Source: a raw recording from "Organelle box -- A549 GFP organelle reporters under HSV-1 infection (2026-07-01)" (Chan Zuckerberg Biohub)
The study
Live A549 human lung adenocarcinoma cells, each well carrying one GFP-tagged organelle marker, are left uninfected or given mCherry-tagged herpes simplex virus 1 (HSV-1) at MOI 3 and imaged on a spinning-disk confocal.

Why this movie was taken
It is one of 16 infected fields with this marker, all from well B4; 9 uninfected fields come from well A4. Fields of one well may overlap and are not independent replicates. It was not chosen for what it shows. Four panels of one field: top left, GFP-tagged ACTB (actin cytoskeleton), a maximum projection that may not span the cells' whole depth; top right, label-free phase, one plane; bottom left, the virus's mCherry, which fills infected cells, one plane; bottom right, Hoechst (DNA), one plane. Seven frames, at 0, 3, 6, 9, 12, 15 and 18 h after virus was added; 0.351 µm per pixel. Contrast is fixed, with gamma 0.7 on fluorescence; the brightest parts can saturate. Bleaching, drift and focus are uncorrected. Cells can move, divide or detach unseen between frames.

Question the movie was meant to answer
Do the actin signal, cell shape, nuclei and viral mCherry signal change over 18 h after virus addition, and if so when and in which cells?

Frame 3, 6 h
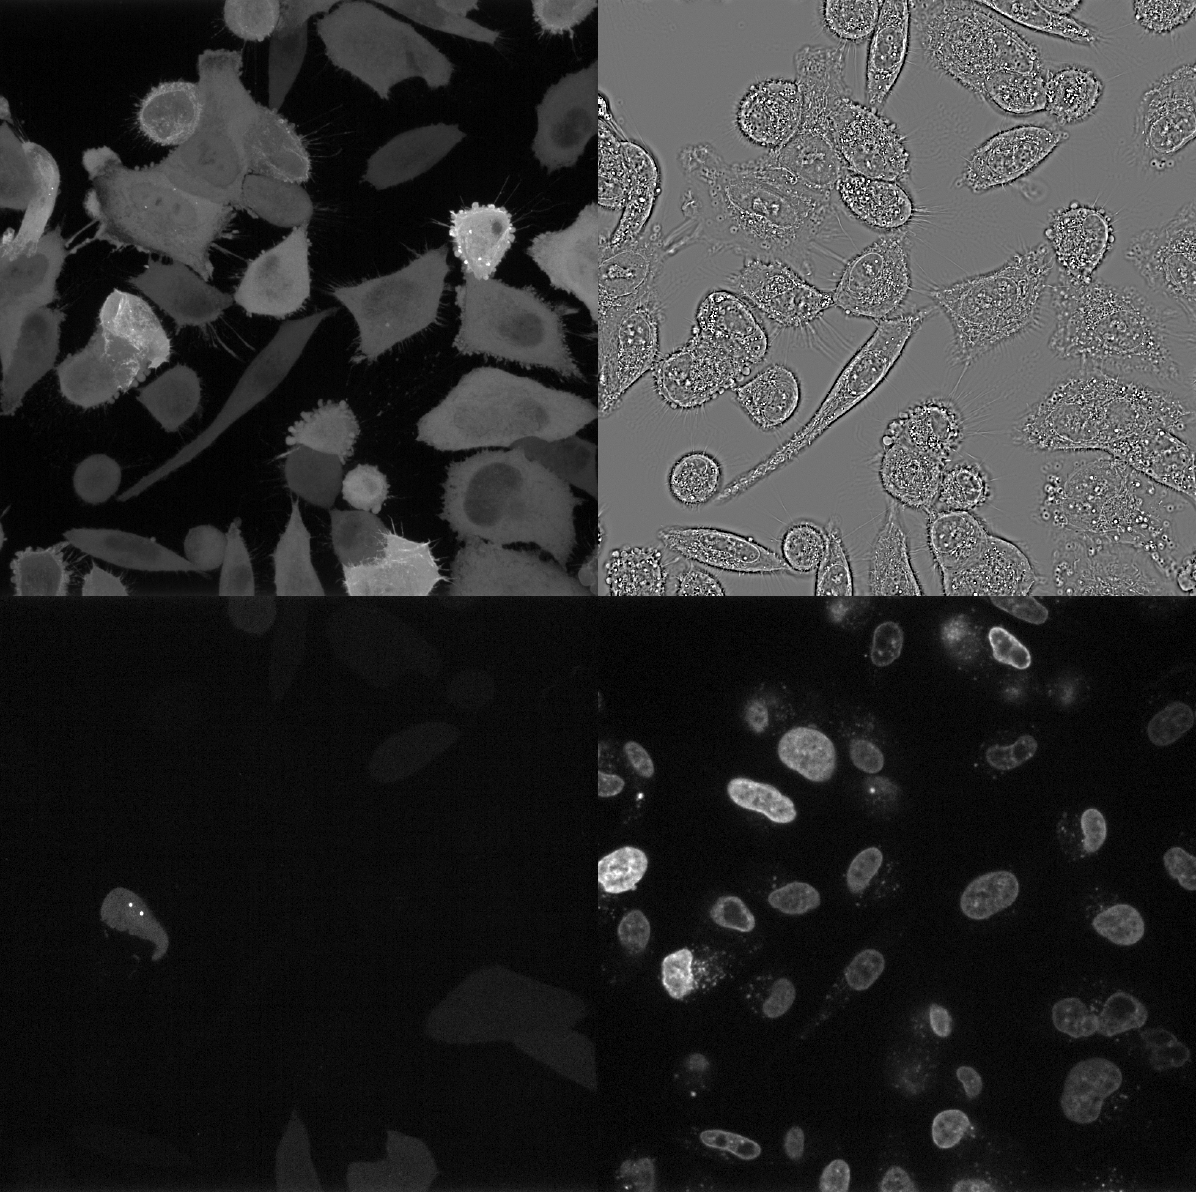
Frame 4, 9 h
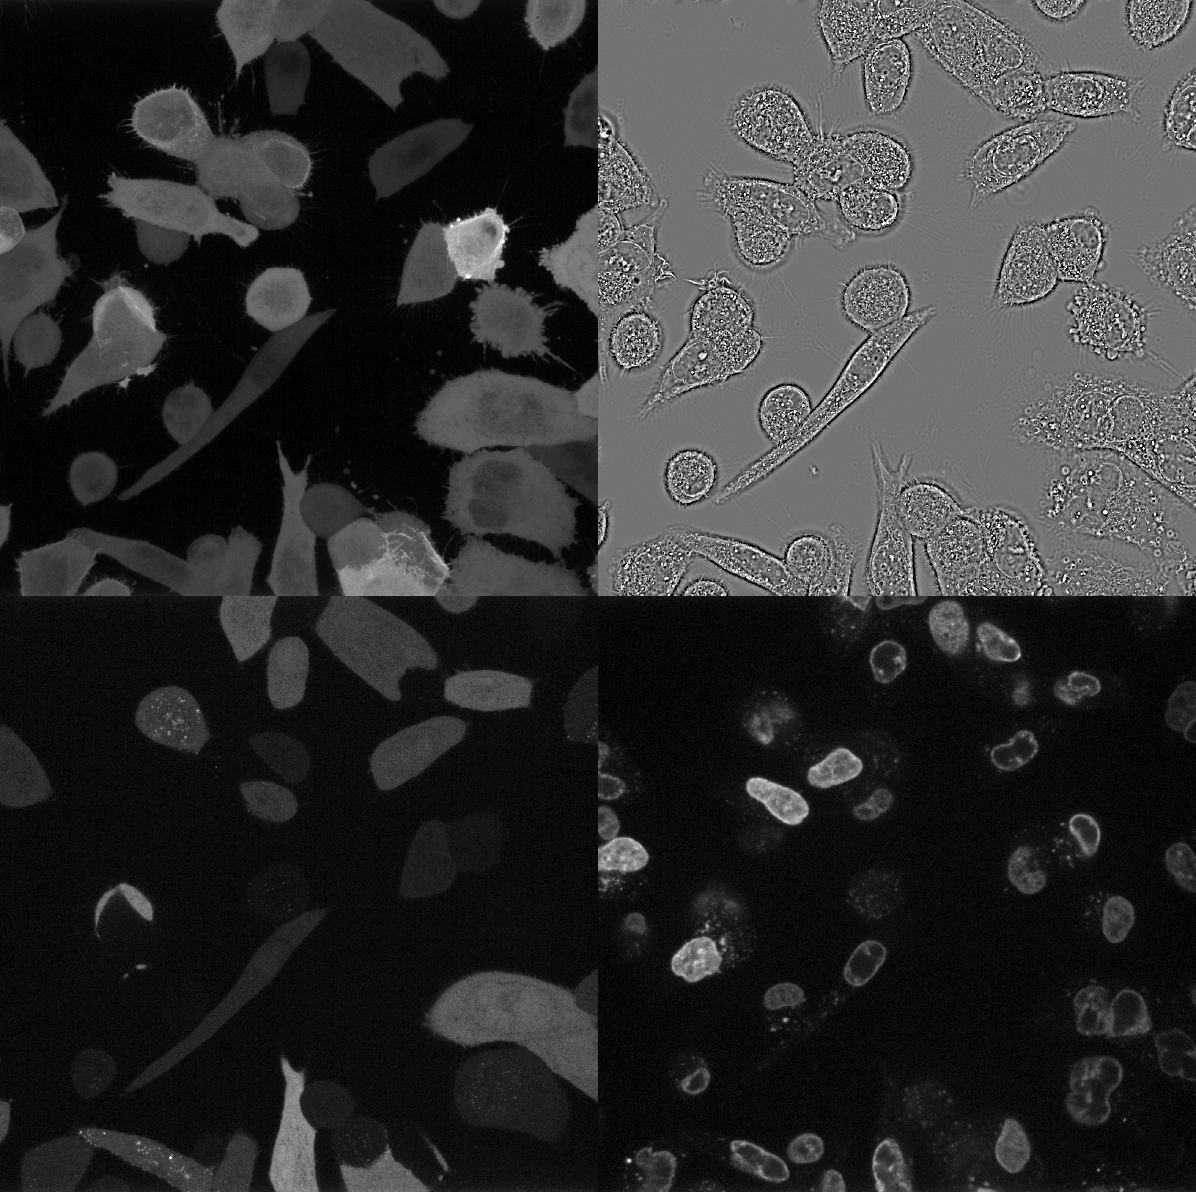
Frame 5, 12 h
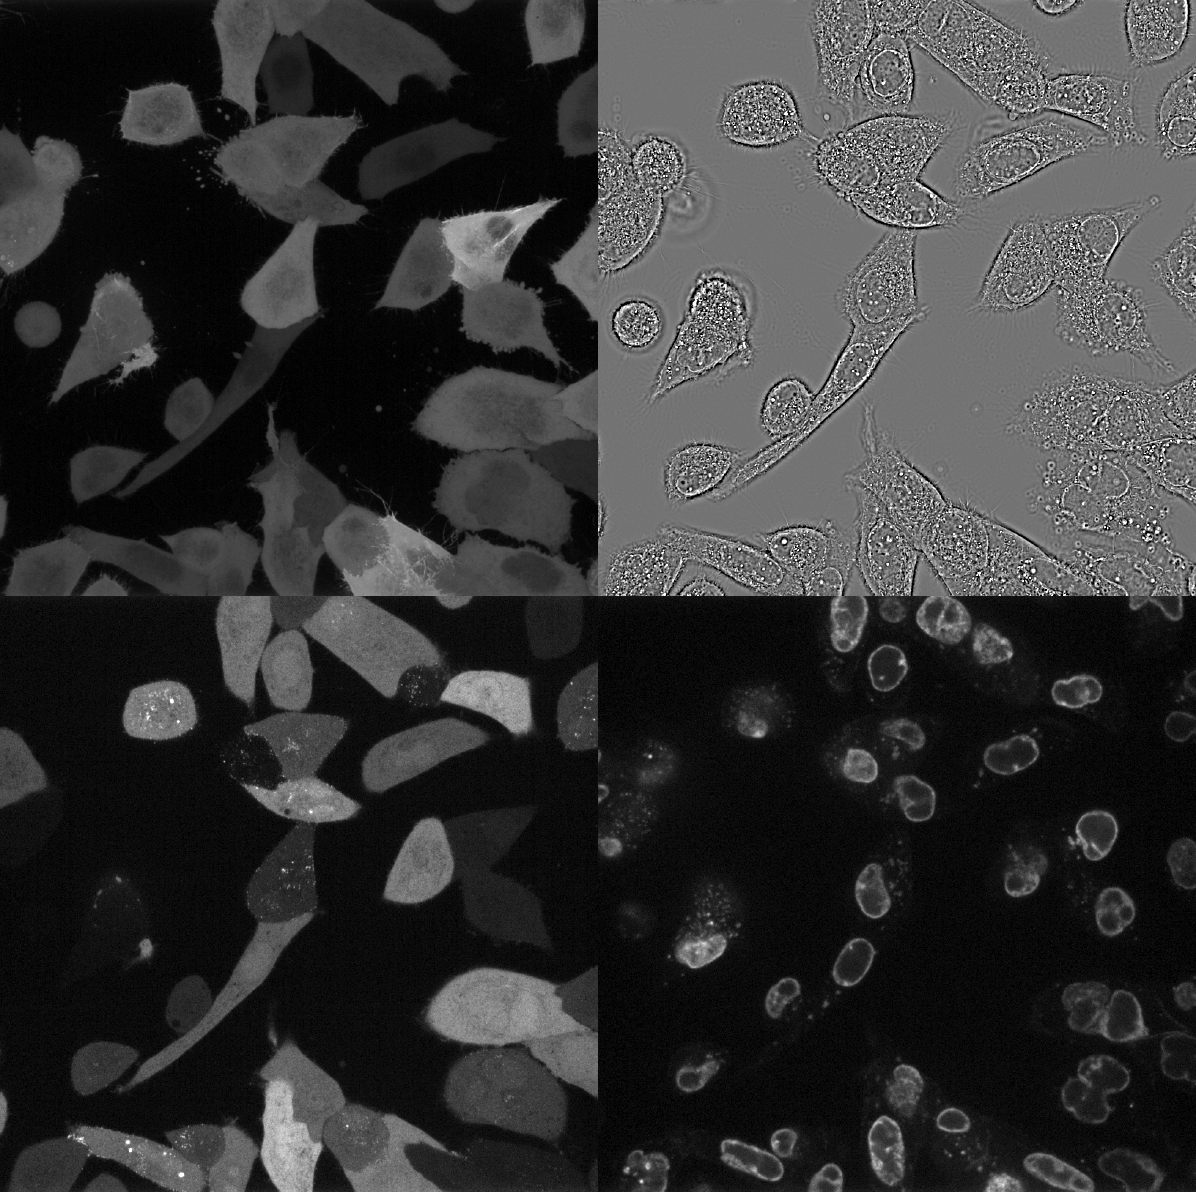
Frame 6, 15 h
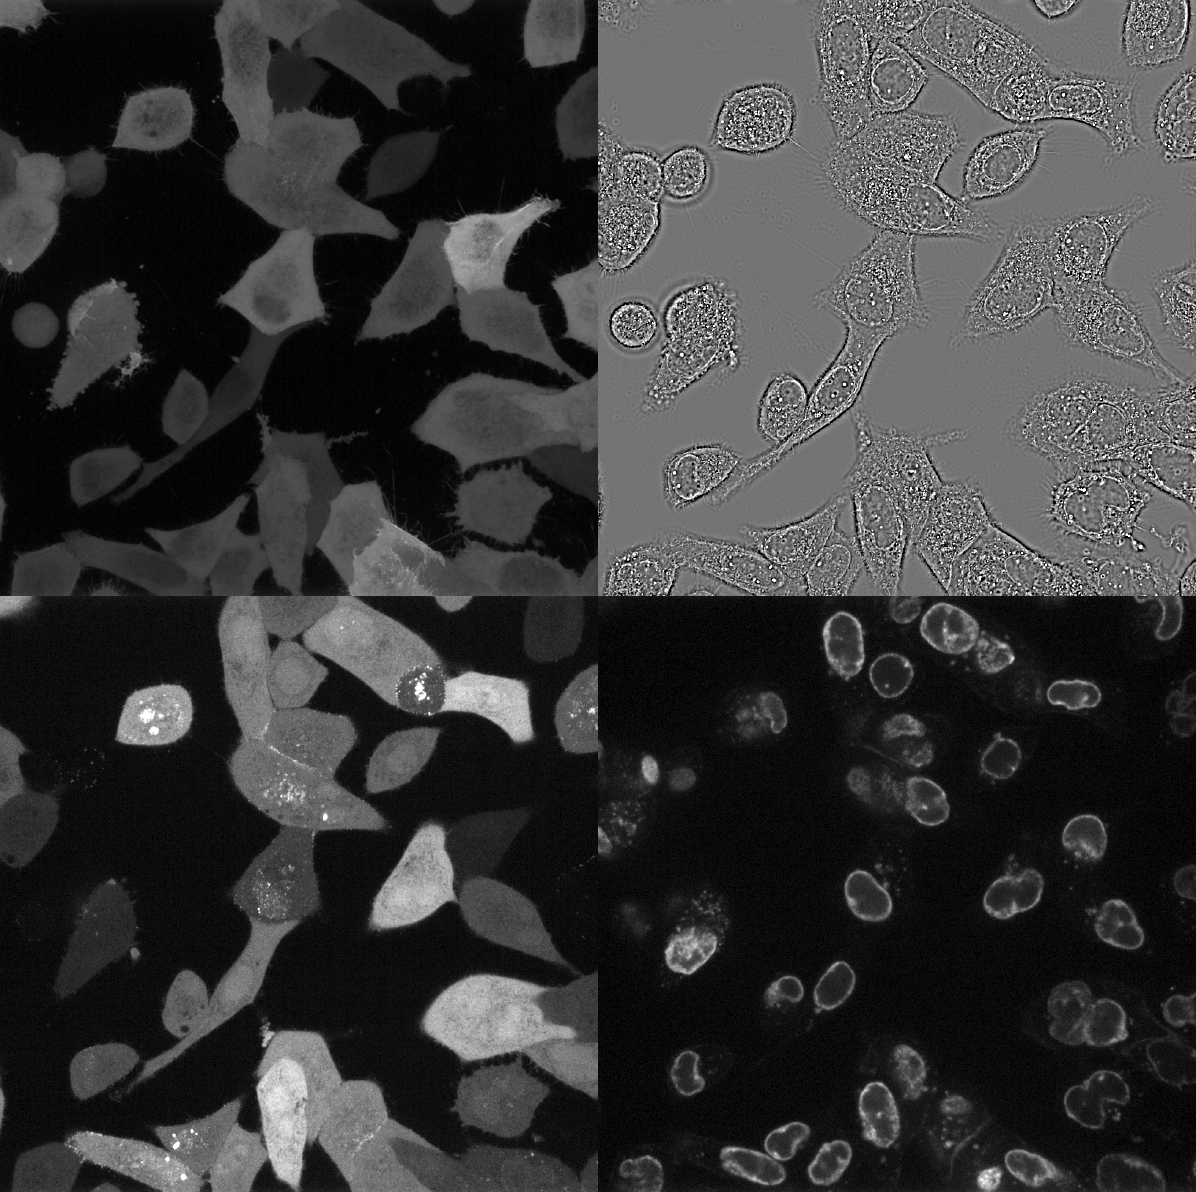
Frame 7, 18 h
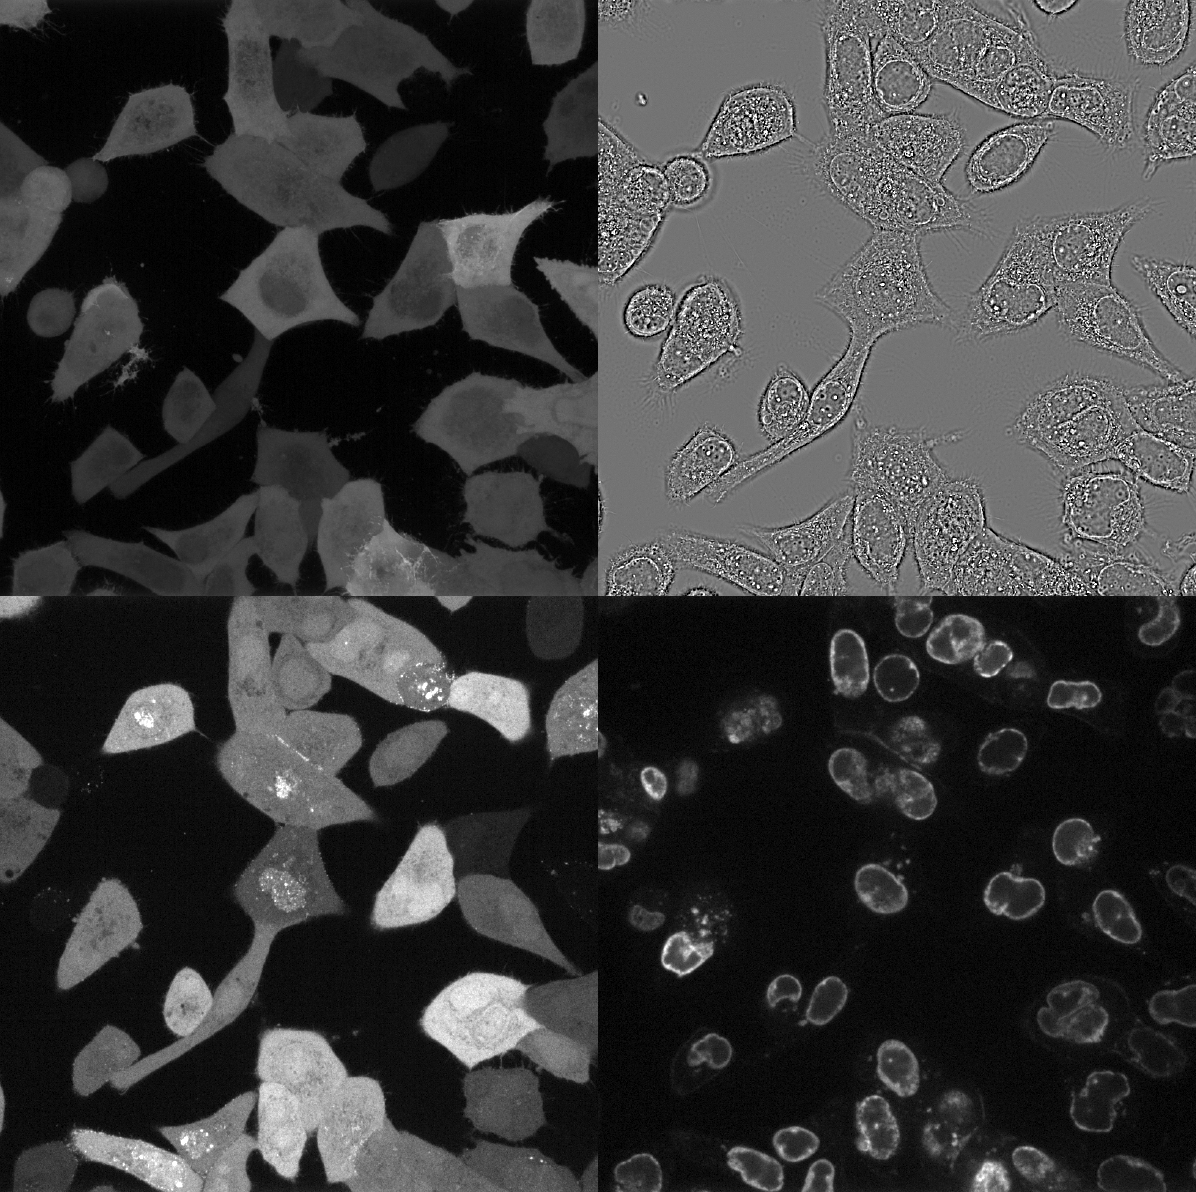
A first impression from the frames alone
Infected cells seem to take two forms: bright diffuse mCherry with few puncta, or dim diffuse mCherry with many bright puncta. Seen: the brightest diffuse cells look nearly smooth, while several of the most punctate cells have a dark cytoplasm and touch or nearly touch brighter cells. This does not fit a single programme in which puncta simply follow accumulation of diffuse reporter. Inference: the dim punctate cells may have taken up virions, vesicles or debris from productive neighbours, may degrade the reporter into lysosomes, or may make a tagged structural protein in different proportions. The central two-nucleus cell and the isolated upper cell have both diffuse signal and puncta, so the split is not absolute.

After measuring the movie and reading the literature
A minority of HSV-1-infected cells show punctate mCherry
In four fields of one infected well, about one reporter-positive cell region in six has bright red viral-reporter spots while the rest are evenly red; having spots is largely unrelated to how red the cell is, half of the spotted cells followed from 9 h still had spots at 18 h (7 of 14, against 2 of 65 smooth ones), and the cause is untested.

In A549 cells infected with a mCherry HSV-1 said to fill cells, the first reader saw bright smooth and dim punctate cells. The named cells are real: the wedged cell is dark at 9 h, speckled at 12 h and holds saturated clusters at 15 h; the cell above the spindle is punctate when its cytoplasm is barely above background. Spots this bright are essentially absent from two uninfected fields.

They do not form a separate dim class. In four fields of one well, punctate regions number 17/114, 29/158, 29/175 and 23/181 at 9, 12, 15 and 18 h, in every brightness third; at the main threshold diffuse signal and puncta density are uncorrelated, and the loosest threshold gives a weak positive trend. Spiked spots were found about equally in dim and bright cells at 12 h, less well in bright cells at 18 h. The segmentation is imperfect: about 18 of 23 calls at 18 h look right and some punctate cells are missed. The two named dim cells that stay separate brighten. The central two-nucleus cell probably formed by fusion of a dark punctate and a bright cell, one event across a 3-h gap.

Puncta partly persist: 7 of 14 cells punctate at 9 h were punctate at 18 h, against 2 of 65 smooth ones. So puncta are not a stage all cells had reached by 18 h, but half of punctate cells lost the call, through biology, focus or rising diffuse signal. One field, B_4_14, supplies 10 of the 23 at 18 h.

The cause is untested. Uptake from bright neighbours finds no support in contacts (for example 6/8 punctate against 32/44 smooth dim cells at 12 h), though cases are few, and the wedge fits it at first. Two cells have grain-filled nuclei at 18 h, with 30/62 and 38/95 puncta in about a fifth of the area, which neither lysosomes nor uptake explains easily. But this does not generalise: nuclear enrichment was significant in 4/12, 1/21, 3/23 and 0/17 punctate regions, and pooled counts were near chance from 12 h on. More than one kind of punctum is likely.

The two patterns resemble capsid-tagged and soluble reporters in pseudorabies virus, and tagged HSV-1 capsid fills nuclei with grains. That is a lead, not identification: one mCherry plane every 3 h, construct unstated, no stain. Plaque-purifying and sequencing the stock, and capsid and LAMP1 staining, would separate mixed virus, assembly, lysosomes and aggregation. What is left as new is modest: a partly persistent punctate minority, unrelated to reporter amount, in one well.

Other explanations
(1) Uptake from brighter neighbours. For: the wedge and dark cells have puncta before diffuse signal, some at the rim, and touch bright cells; punctate regions touch each other more than chance at 18 h (11 v 5.2, p 0.016; 0.06-0.17 at other times; split cells can inflate this). Against: no brighter-neighbour enrichment (few cases); 2 cells with nuclear puncta; upper isolated cell. About 15%.
(2) mCherry in lysosomes or autophagosomes. For: juxtanuclear clusters, mostly non-nuclear-enriched puncta. Against: cannot explain the 2 nuclear cases; no match with Hoechst cytoplasmic granules, which are not a lysosome marker. About 20%.
(3) Non-specific mCherry aggregates. Near-zero rho argues against a simple concentration effect, weakly; about 15%. Remainder: mixture of causes.
(4) Stage that all cells reach later. Fraction does not rise and 63/65 followed smooth cells were smooth at 18 h; later times not filmed.
(5) Artefact. mCherry is one plane, so focus or an overlying cell can hide or add puncta, and part of the loss of puncta may be focus, saturation or rising diffuse noise. It could not readily create growing puncta within a persisting outline. GFP maximum projection affects outlines only.
(6) Fusion: the central two-nucleus cell probably arose by joining dark punctate and bright cells (diffuse 14 and 328 at 12 h; 277 and 265 at 15 h). One event, 3-h gap, and GFP stayed unequal (79 v 68).

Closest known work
Nearest: PMC3116869 (opened in passages): pseudorabies VP26-mRFP gives punctate nuclei then cytoplasmic puncta, while a soluble dTomato virus fills cells evenly. Same pair of patterns; there two known viruses in rat neurons, here one nominal HSV-1 in A549, and only 2 cells with clear grain-filled nuclei. PMC3432071 (opened): HSV-1 VP26 gives capsid-filled grainy nuclei, cytoplasmic dots and aggregates; grainy nuclei are the majority by 8 h there. PMC4664988 (opened in passages): fluorescent alphaherpesviruses recombine and evolve; no such minority in the passages read. PMC6570482 (opened in passages): strong single-cell HSV-1 variability; no puncta classes in those passages. PMC10542126 (opened in passages): YFP plus mCherry-VP26 HSV-1. PMC4431828 (opened in passages): VZV fusion transfers diffuse reporter; capsid and IE62/ORF10 fusions also give puncta. Left as new: only the partly persistent coexistence of punctate and smooth cells in this one infection.

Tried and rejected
Inverse puncta/diffuse relation: not found. Detection bias: tested by spike-in, slight loss in bright cells at 18 h. Brighter-neighbour effect: not found, low power. General nuclear (capsid-like) enrichment: tested and not found. Punctate-punctate contacts: significant with the old segmentation, only at 18 h with corrected registration, and inflated by split cells; not claimed. Field overlap: best 200-pixel tile match between different fields 0.57-0.67 against 1.0 with itself; no overlap found, but small overlaps were not tested. Panel offset: checks and the linking table in a check used a 4-pixel error; checks and the images in a check are corrected. GFP/mCherry fine texture correlates less in punctate than in smooth cells, so puncta are not bleed-through copies of the actin signal. A check failed on a syntax error.

